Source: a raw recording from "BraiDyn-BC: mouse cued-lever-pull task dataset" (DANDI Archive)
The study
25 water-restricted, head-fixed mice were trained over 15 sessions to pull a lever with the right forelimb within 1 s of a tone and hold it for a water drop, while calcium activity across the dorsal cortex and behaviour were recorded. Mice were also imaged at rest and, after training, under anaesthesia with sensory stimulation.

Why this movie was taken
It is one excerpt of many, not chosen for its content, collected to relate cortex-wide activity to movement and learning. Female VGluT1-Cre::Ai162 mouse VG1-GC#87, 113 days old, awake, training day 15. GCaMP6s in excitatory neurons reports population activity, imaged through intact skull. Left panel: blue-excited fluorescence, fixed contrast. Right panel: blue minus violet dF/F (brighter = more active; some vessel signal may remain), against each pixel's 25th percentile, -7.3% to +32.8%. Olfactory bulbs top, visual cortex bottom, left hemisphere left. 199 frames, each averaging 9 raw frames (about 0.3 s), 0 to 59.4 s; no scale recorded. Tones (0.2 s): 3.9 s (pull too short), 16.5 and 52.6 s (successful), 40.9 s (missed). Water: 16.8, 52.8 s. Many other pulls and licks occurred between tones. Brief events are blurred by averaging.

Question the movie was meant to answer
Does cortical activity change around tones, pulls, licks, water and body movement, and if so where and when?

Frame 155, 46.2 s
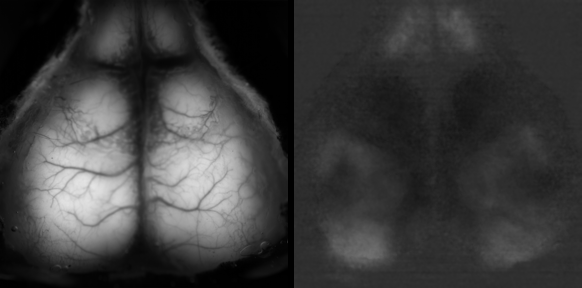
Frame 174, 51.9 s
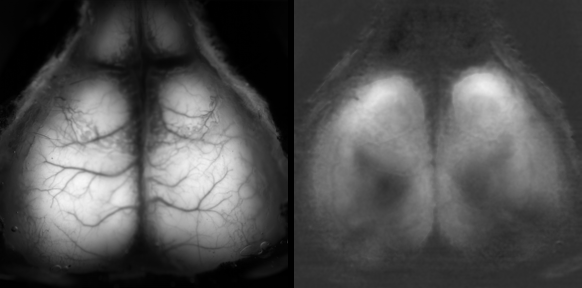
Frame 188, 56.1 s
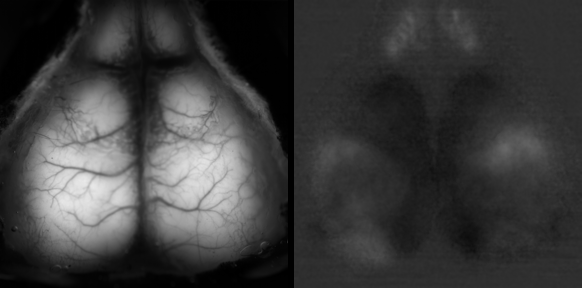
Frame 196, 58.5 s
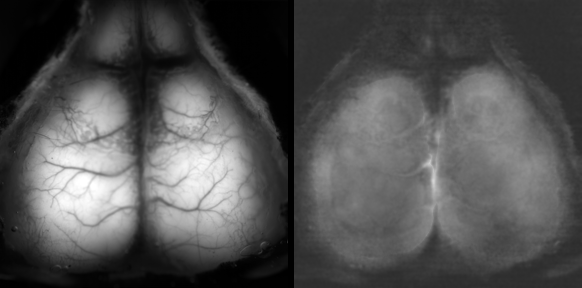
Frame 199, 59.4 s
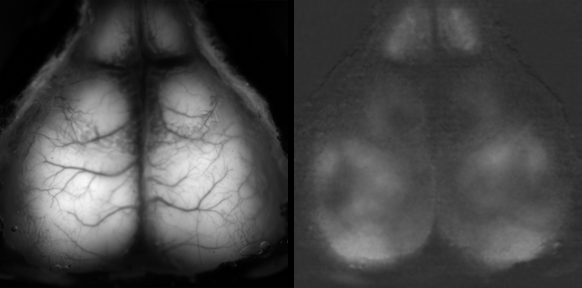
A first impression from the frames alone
Frontal network climbs for about 2 s before an unpredicted tone while the mouse is nearly still. Frames show paired frontal bands at 50.7 s over a quiet limb cortex, very strong by 51.9 s, with most of the cortex active by 52.5 s. The notes log no pull or lick from 48.9 s, the lowest body load of the clip, a tone at 52.6 s and a pull at 52.8 s. The sinus stays dark, so a venous flare does not explain it. Inference: a self-timed action was being prepared and happened to coincide with the tone, so a 'successful cued' pull may really be self-initiated. If common, trial labels would mix cued and self-paced actions.

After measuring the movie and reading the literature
Frontal cortex rises before a predictable go tone
In one mouse the front of the cortex lit up for about two seconds before a go tone, but the tone was roughly predictable, only 7 of that mouse's 16 tones followed such high activity and none of 6 did in two other mice, and without the behaviour video we cannot say whether this is preparation, expectation or unseen movement.

The one test that would settle the cause, the face and body video, could not be run. The tests that could be run on reaction time and on hits versus misses came out against the first reader's inference.

What is seen is one clear event. From 50.4 s both anterolateral frontal fields brightened over dark limb cortex, reached about 25% dF/F at 51.9 s, and were joined by medial frontal, retrosplenial and lateral somatosensory cortex. It is in the blue fluorescence alone and survives moving the region. Averaging cannot smear tone activity back to its peak, which ended 0.4 s before the tone. The data are motion-corrected, so a still image does not prove a still mouse.

Two parts of the description change. The wave crested and was falling when the tone came. And the tone was roughly predictable: the interval is 3-4 s and a pull extends it by 3-4 s. Of 20 tones with an earlier logged pull, 15 came 3.4-4.0 s after it, and the other five 4.3-5.0 s after the previous tone.

Does it repeat? High frontal level before the tone occurred at 2 of 4 tones here, 3 of 3 on day 7 and 2 of 9 on day 10 in this mouse, and 0 of 6 in two others. Against quiet moments of the same clips, the main clip and day 7 stand out (p 0.011, 0.006), but the main clip does not once the index tone is removed (p 0.16), and day 10 and the other mice do not. Frontal level rises with time since the last action on days 15 and 7 (rho 0.45, 0.67), yet only 5 of 10 gaps here end higher than they began, and three task movies show no such trend. The map resembles that before 8 of 17 other actions, modestly above chance.

I lean to a timed readiness state on some trials (0.4), but unlogged movement (0.35) and a spontaneous wave (0.23) are close. Against readiness, the 16.5 s trial had no rise but the same 0.2 s reaction time, a tone after a 25% wave on day 10 was missed, and of four tones answered within 0.1 s only two followed high frontal level. Self-initiation of this pull, and mixing of trial labels, are untested.

Cortex-wide activity seconds before self-timed lever pulls under a 3 s lockout is published (PMC9671502). What remains is one mouse's frontal wave before a withholding-dependent tone, and a useful caution: these tones should not be treated as unexpected.

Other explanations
1. Unlogged face, whisker, paw or posture movement from about 50.4 s (0.35). For: spread to lateral somatosensory and retrosplenial cortex; large frontal waves on day 10 with no logged action for many seconds; the source reports nose and forepaw movement before pulls. Against: lowest body load, but that sensor may miss whisking. Untested without video.
2. Spontaneous frontal wave coinciding with the tone (0.23). For: index tone drives the main result; frontal level at least 0.8 SD is found in 10% of quiet moments in main, 23% on day 7 and 29% on day 10. Against: 3 of 3 tones on day 7. 
3. Expectation alone versus action preparation: inside the 0.4, not separable. 
4. Blood flow, motion or display artefact (0.02). Against: blue channel, late sinus flare, region shifts.

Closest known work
Nearest: PMC9671502 (Mitelut 2022, passages opened): wide-field calcium imaging of head-fixed mice pulling a lever for water with a 3 s lockout; pulls predictable 3-5 s ahead; average signal increasingly stereotyped before pulls in motor and limb cortex; body movements fall before pulls; 4 of 6 mice learned the lockout. Same: multi-second cortex-wide activity before pulls under a withholding rule. Differs: no tone, limb cortex most informative, motor inhibition from about 5 s. Left as new: only a frontal wave before a tone that itself depends on withholding, in one mouse. 
PMC12851927 (passages opened): ramping frontal spikes time licks, and some neurons predict lick time before the cue. Differs: electrophysiology, cue starts the interval. 
PMC11762298 and PMC6112854 (abstracts only): human foreperiod anticipation; monkey preparatory activity however movement starts. Differ in species and method.

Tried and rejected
Reaction time versus pre-tone level: rho -0.07, p 0.79; versus rise: rho -0.42, p 0.10 (n=16, five movies mixed, 0.1 s timing). Responded versus missed: p 0.86. 
Peak level versus gap before untoned pulls: rho 0.20 main, 0.6 day 7, 1.0 day 10 (n=3), 0.5 GC130, -0.45 GC122; none usable. 
Circular-shift tests of pre-tone level (p 0.039 main, 0.011 day 7, 0.039 day 10) are discounted because shifted times fall inside pull bouts; against quiet moments day 10 is p 0.24. The circular-shift p for the time trend (0 of 183 shifts in main and day 7) has the same weakness: by construction gaps follow the end of an action. 
Fast responses: of 4 tones with a logged pull or lick within 0.1 s, 2 had high frontal level (3.9 and 52.6 s, main) and 2 did not (day 10 54.9 s, GC122 3.8 s; z -0.12, -0.63), so fast responses are not evidence for the wave. 
Map match: 8 of 17 other actions in main had a frame in the preceding second with r at least 0.75 to the 51.3-51.9 s map, against 25% by chance (p 0.039); 9 of 17 did not, some negative. My earlier quoted matches were the best of 199 frames. 
Small rises outside this mouse: GC130, 7% before 24.9 s (z 0.75). 
Regions were placed by hand; thresholds of 0.8 SD and r 0.75 were chosen after seeing the data.

